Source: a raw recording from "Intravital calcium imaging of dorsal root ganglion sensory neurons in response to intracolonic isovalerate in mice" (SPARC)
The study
The authors image the surgically exposed L6 dorsal root ganglion of live, isoflurane-anaesthetised NaV1.8-GCaMP6s mice, at baseline and after isovalerate (200 μM) is delivered into the colon through a rectal catheter. A separate group receives alosetron, a 5-HT3 receptor antagonist, 10 min before isovalerate. Males and females are used.

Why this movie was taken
It is one of many recordings collected to test whether isovalerate affects sensory neuron activity and whether serotonergic signalling is involved. This mouse is in the alosetron plus isovalerate group. Which protocol step this file covers, and when any enema is given, is not recorded. Single confocal view; grey is GCaMP6s in NaV1.8 neurons, brighter when calcium rises. 185 frames, about 1 s apart, 0 to about 187 s; 1.66 µm per pixel (field about 850 µm wide). Lightly smoothed, gamma 0.7, one contrast for the whole movie, so brightness cannot be compared between movies. Movement is not corrected, so shifts in position or focus can change brightness. The recording was not chosen for what it shows and may be uneventful.

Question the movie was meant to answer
Does GCaMP6s brightness in individual ganglion neurons change during this recording, and if so, in which cells and when?

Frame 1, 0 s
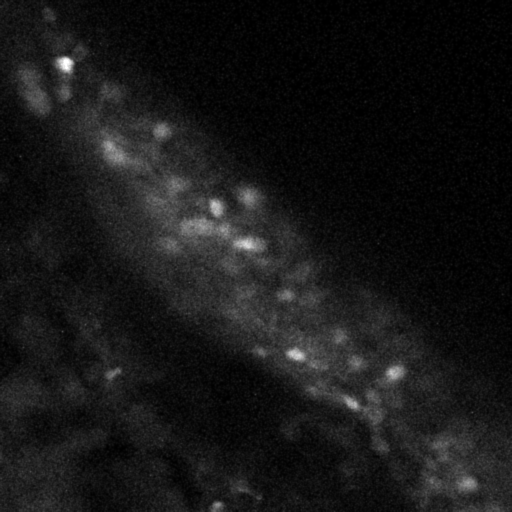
The L6 dorsal root ganglion holds the cell bodies of sensory neurons whose single axon splits, one branch running to peripheral tissue, including the colon for a minority of cells, and the other to the spinal cord. NaV1.8 restricts GCaMP6s largely to nociceptors and related small-to-medium neurons. When spikes from the periphery invade a soma, voltage-gated channels admit calcium and the sensor brightens, fading over seconds as calcium is cleared.

In other work, isovalerate, a product of bacterial amino-acid fermentation, makes enterochromaffin cells in the gut lining release serotonin, which excites nearby afferent endings through 5-HT3 receptors. Alosetron should block that step, so this group tests how far any neuronal response depends on it. Whether either drug is on board here is unknown.

The ganglion crosses the field as a diagonal band, with roughly a dozen distinct bright somata, about 20 to 30 µm across, among many dim ones and a diffuse haze, probably from out-of-focus neurons and fibres. The brightest cells may have raised calcium, but may equally express more sensor or lie nearer focus. One frame cannot separate these, so this is only a starting level; activity would show as a rise and fall in one soma while its neighbours stay steady.

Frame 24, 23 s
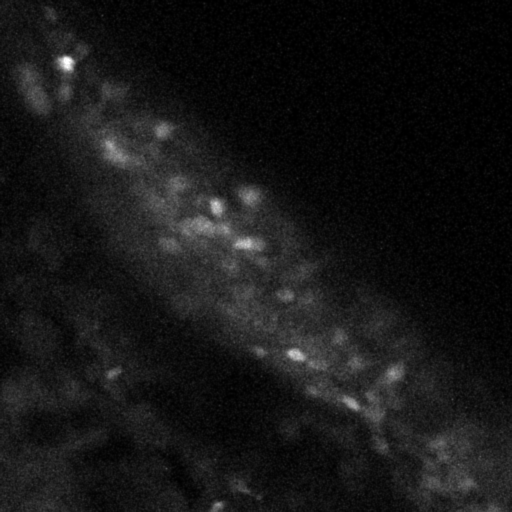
Two neurons toward one end of the ganglion lose GCaMP6s signal while most others stay within about 10%, and no soma shows a clear rise. One, in the loose cluster at that end, loses about 40% within roughly 6 s and then levels off near its neighbours. A steep fall that slows toward a floor is what calcium clearance looks like after a burst that ended just before recording began, as membrane pumps, the endoplasmic reticulum and mitochondria take up the load. The other, near the ganglion's outer edge, loses about a third, mostly between 12 and 16 s, then sits on a plateau. If this is calcium, its firing probably slowed there without stopping.

A focus shift remains possible, since nearby somata also dim slightly. They lose far less, however, and the tissue here moves sideways by well under 1 µm.

The near-steady signal in most mid-ganglion neurons argues against strong ganglion-wide bleaching and suggests it is largely resting sensor fluorescence. Neither fade can be tied to isovalerate or alosetron.

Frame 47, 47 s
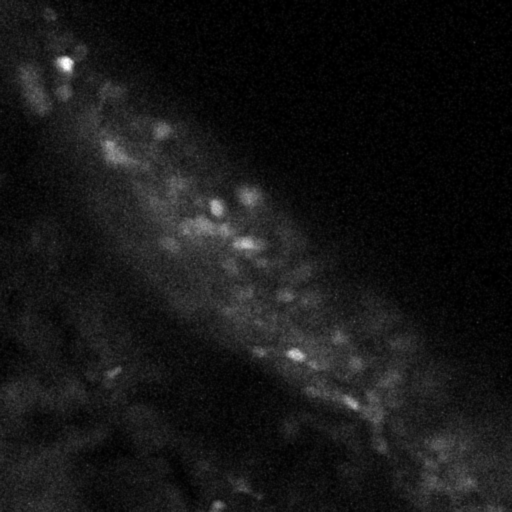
The neuron near the ganglion's outer edge abruptly loses about half its remaining GCaMP6s signal, holding until about 35 s, falling within some 5 s and then staying low. Clearance from a single earlier load would not give a plateau and then a late drop. Continued firing that stopped near 36 s would, because GCaMP6s fades over seconds once calcium entry ends.

The faint, elongated patch left behind is centred about 10 µm from the soma, and its far end keeps the same brightness before and after the drop. It is therefore probably a dim neighbour that the active cell had been outshining, and the apparent displacement does not require tissue movement.

A dim soma just beyond it, along the outer edge, nearly doubles its signal within about 3 s near 29 s and stays raised. A step this quick suggests the start of repeated firing. It comes several seconds before the outer-edge cell drops, so one change of plane cannot easily explain both, though local depth movement is not excluded. Most mid-ganglion neurons hold their signal, with a few dimming slowly, and nothing suggests a shared response.

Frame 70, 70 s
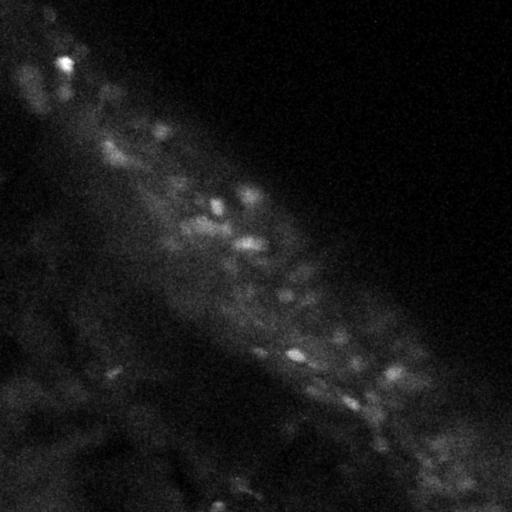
The neuron near the ganglion's outer edge switches back on: its GCaMP6s signal doubles between 47 and 53 s, then climbs further and is strong and compact at 70 s. If this is calcium, a single short burst is unlikely, because pumps and stores would clear most of it within several seconds. Repeated firing or a maintained depolarisation could keep calcium channels opening, and the earlier drop would then be a pause.

The rounder outline fits an active soma again outshining the steady, elongated neighbour beneath it, so movement is no longer needed to explain the shape, although depth changes remain possible.

Other cells change at different times. The dim soma that stepped up earlier sinks back by about 65 s, and one in the loose cluster flickers up briefly near 61 s. In the mid-ganglion, one half of a bright elongated pair dims until about 62 s and recovers by 70 s with little change in its partner, which points to two neurons with separate activity, or to a small local tilt. The bright neurons along the opposite edge hold nearly steady. Nothing here identifies a colonic input.

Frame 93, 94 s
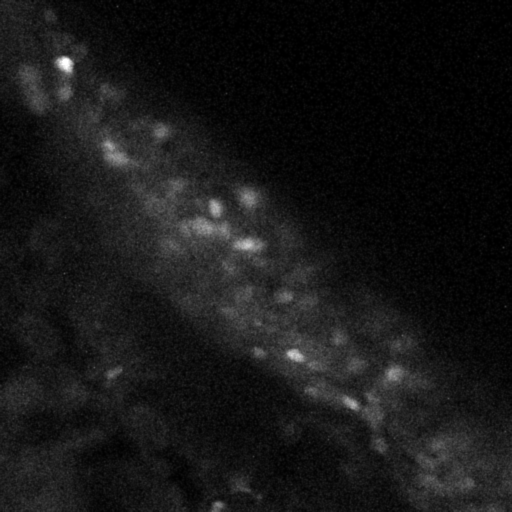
Several neurons become active in this interval, the recording's clearest calcium transients so far. Just beyond the outer-edge cell, one soma rises about fivefold between 70 and 74 s, is half gone by 78 s and is back near its starting level by about 85 s. A second, abutting the outer-edge cell, rises over threefold by 73 s, then falls only partway and stays raised to 94 s. A third, farther toward that end, fires in two bursts, peaking near 75 and 86 s, and a fourth, in the loose cluster, peaks near 75 s. A quick rise and slower fall fit bursts of spikes opening calcium channels, followed by clearance; the partial fall suggests continued firing.

Activity then appears elsewhere: at about 80 to 90 s another cluster cell and three mid-ganglion cells brighten for several seconds each. The first four onsets are spread over about 4 s, and most neighbours do not change with them, so a single movement through focus is unlikely.

The outer-edge cell stays bright and most other neurons do not join. The timing suggests a loose common drive, perhaps shared peripheral input, but neither its source nor any link to the colon is visible.

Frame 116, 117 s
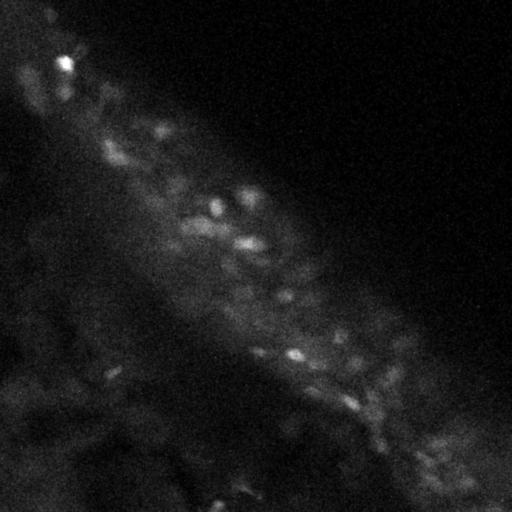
The neuron near the ganglion's outer edge loses about half its GCaMP6s signal, declining gradually from about 98 s. If this is calcium, entry has probably tapered as firing slowed, since clearance after one abrupt stop would put most of the fall in the first few seconds. High signal, loss, recovery and renewed loss over two minutes suggest slow waxing and waning of activity in this one cell. The elongated shape returns as the soma dims, as expected if a steady dim neighbour lies beneath it, though slow depth drift could add to the loss.

The neuron abutting it, raised since about 70 s, drops to its starting level between 103 and 109 s, which looks like the end of sustained firing. Two cells in the loose cluster show brief transients: the one that was fading when recording began jumps by about half near 100 s and decays over several seconds, and another at the cluster's outer side doubles near 107 s.

The neurons with the largest brief events around 74 to 86 s do not repeat, and most mid-ganglion neurons hold their signal. Activity is again scattered, with no basis for assigning it to isovalerate or any absence to alosetron.

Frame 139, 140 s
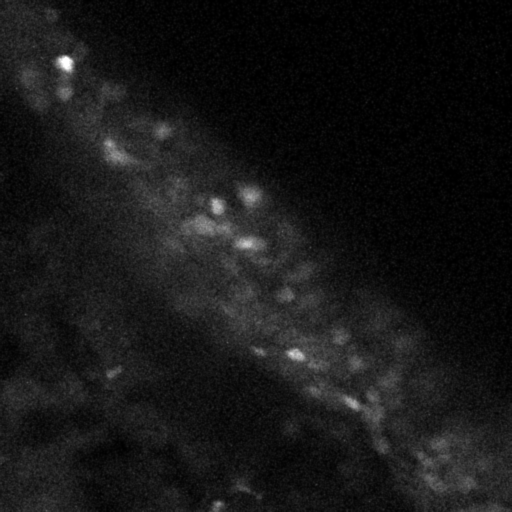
The ganglion quietens between 117 and 140 s, with only small, brief calcium rises. The cell abutting the outer-edge neuron, previously active for over half a minute, flickers up near 121 and 132 s and returns to baseline each time, probably short bursts of a few spikes. A mid-ganglion neuron brightens weakly near 124 s and fades over several seconds. Neither is joined by its neighbours.

The outer-edge neuron itself loses a further 40% or so of its GCaMP6s signal and flattens out as a dim patch. If its earlier signal was calcium, its firing has probably stopped or become too sparse to keep calcium above resting level, and pumps and stores have cleared most of the load. The slow time course also allows some drift out of focus.

Drift is likelier at the opposite end, where a long, dim structure beside the brightest cell slowly fades and blurs without any transient shape. Most of the bright neurons keep nearly the same signal, which strengthens the view that theirs is mostly resting sensor fluorescence. The neurons that fired largest near 74 to 86 s show no repeat, so nothing can be linked to either drug.

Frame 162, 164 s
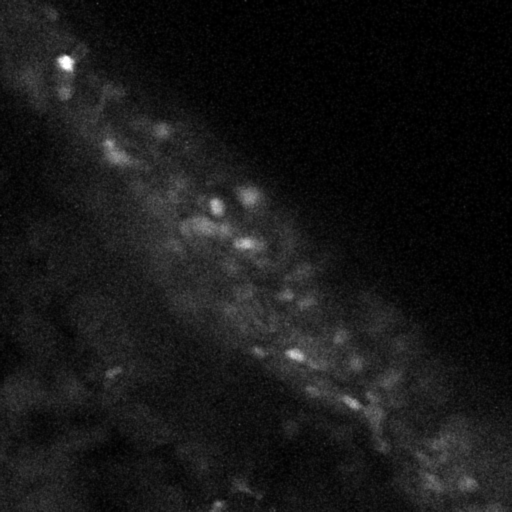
A small neuron in the middle of the ganglion shows a clear calcium transient. Its GCaMP6s signal is barely above the haze until 155 s, doubles by about 160 s and has already lost more than half of that rise by 164 s, while the neuron directly beside it stays level. A rise within about 5 s in one cell, followed at once by decay, fits a short burst of spikes opening calcium channels in the soma.

The loose cluster at one end is active too. One cell brightens briefly near 143 s, one at its outer side stays raised from about 150 s onward, and the cell that was fading when recording began jumps by over half at about 162 s. These cells peak at different times, so they look independent rather than driven together.

At the opposite end, the long, dim structure beside the brightest cell has nearly blended into the haze, which fits slow depth drift there. The neuron near the outer edge does not recover, and most bright neurons hold steady. Sparse, unsynchronised firing like this can be spontaneous: in other work some L4 ganglion neurons fire spontaneously even in control mice (PMC11017743). Neither drug effect can be judged.

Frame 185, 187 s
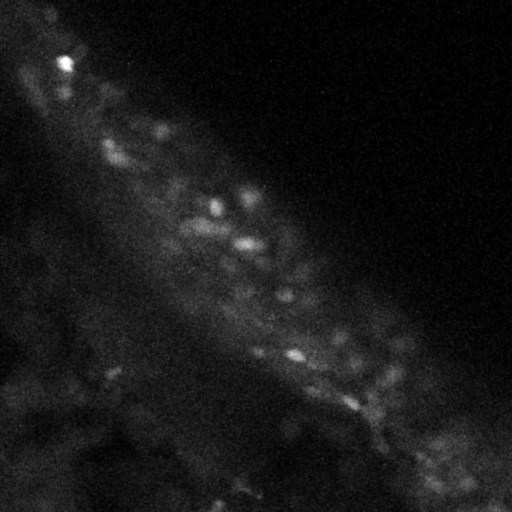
The mid-ganglion neuron that fired near 160 s returns to the haze by about 168 s. A rise within seconds and a fall over several more favour a short burst of spikes followed by calcium clearance, and the neuron beside it stays level, so focus is an unlikely cause.

The loose cluster at one end continues to fire sparsely: the cell that jumped near 162 s fires again at about 171 s and decays within several seconds, and another there is raised from about 170 to 175 s. The neuron near the outer edge, silent since about 135 s, doubles briefly near 174 s and rises again in the last frames. Rises this quick fit calcium entry, so the cell probably remains able to fire.

At the opposite end, the long structure beside the brightest cell, seen at the start and faded since, re-emerges by about 173 s and dims partly by the end. At about 85 µm it is too long for one soma, so it is probably a fibre bundle or adjoining cells moving through focus.

Most bright neurons hold steady. Across three minutes, individual neurons fire brief, mostly staggered bursts, and without a known enema time these cannot be read as a response or as incomplete block by alosetron.

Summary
The L6 ganglion holds sensory cell bodies, mostly nociceptors here, whose spikes can open calcium channels in the soma and brighten GCaMP6s until pumps and stores clear the calcium. Most bright neurons keep a nearly steady signal for 187 s, probably mostly resting sensor fluorescence. Against that background, individual cells fire. A neuron near the outer edge is bright at 0 s, low at 40 to 47 s, bright again from about 52 to 97 s, dim by 135 s, and brightens briefly near 174 s and at the end. Between 70 and 90 s about eight other neurons show transients: four at the same end, starting within about 4 s, then another cluster cell and three mid-ganglion cells. One rises fivefold; another stays raised until about 105 s. Later bursts are scattered, including a mid-ganglion cell at 160 s. One cluster cell, fading at the start, fires again near 100, 162 and 171 s. Slower changes, such as a long structure fading and returning at the opposite end, look more like depth drift.

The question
Yes. GCaMP6s brightness changes in individual neurons, mostly near the outer edge and in the loose cluster at one end, with a few in the mid-ganglion. The brief events rise in a few seconds, fall more slowly, start at different times in neighbouring cells and occur with almost no sideways movement; comparable brief dips are almost absent. That favours calcium over focus. The outer-edge cell's slow changes are less certain. The movie does not test isovalerate or alosetron: the enema time and protocol step are unknown, and no cell is identified as colonic. In another recording from this mouse, several separated neurons jump within a few frames of each other; here the cluster of onsets is looser.

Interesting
First, the outer-edge neuron changes over tens of seconds. It might fire in slow episodes or have a fluctuating membrane potential. The elongated patch left when it dims keeps a steady brightness at its far end, so it is probably a dim neighbour its signal normally masks. Confidence is moderate; fast volume imaging with a calcium-insensitive red marker would test it.

Second, the cells starting within about 4 s of each other near 70 s may share an input, such as overlapping receptive fields, or a movement of the animal. Coupling through satellite glia or gap junctions is possible but less likely in uninjured ganglia: dye coupling was absent in young adult mice and appeared with age (PMC9916822). Confidence is low, since this happened once. Repeated recordings, cross-correlation and a gap-junction blocker would test it.

Third, the persistently bright neurons may express more sensor or hold higher resting calcium, perhaps reflecting a subtype or stress from surgery. Expression seems likelier, but this is a guess. Lifetime calcium imaging, or a ratiometric sensor, followed by subtype staining would help, as would retrograde tracing from the colon.

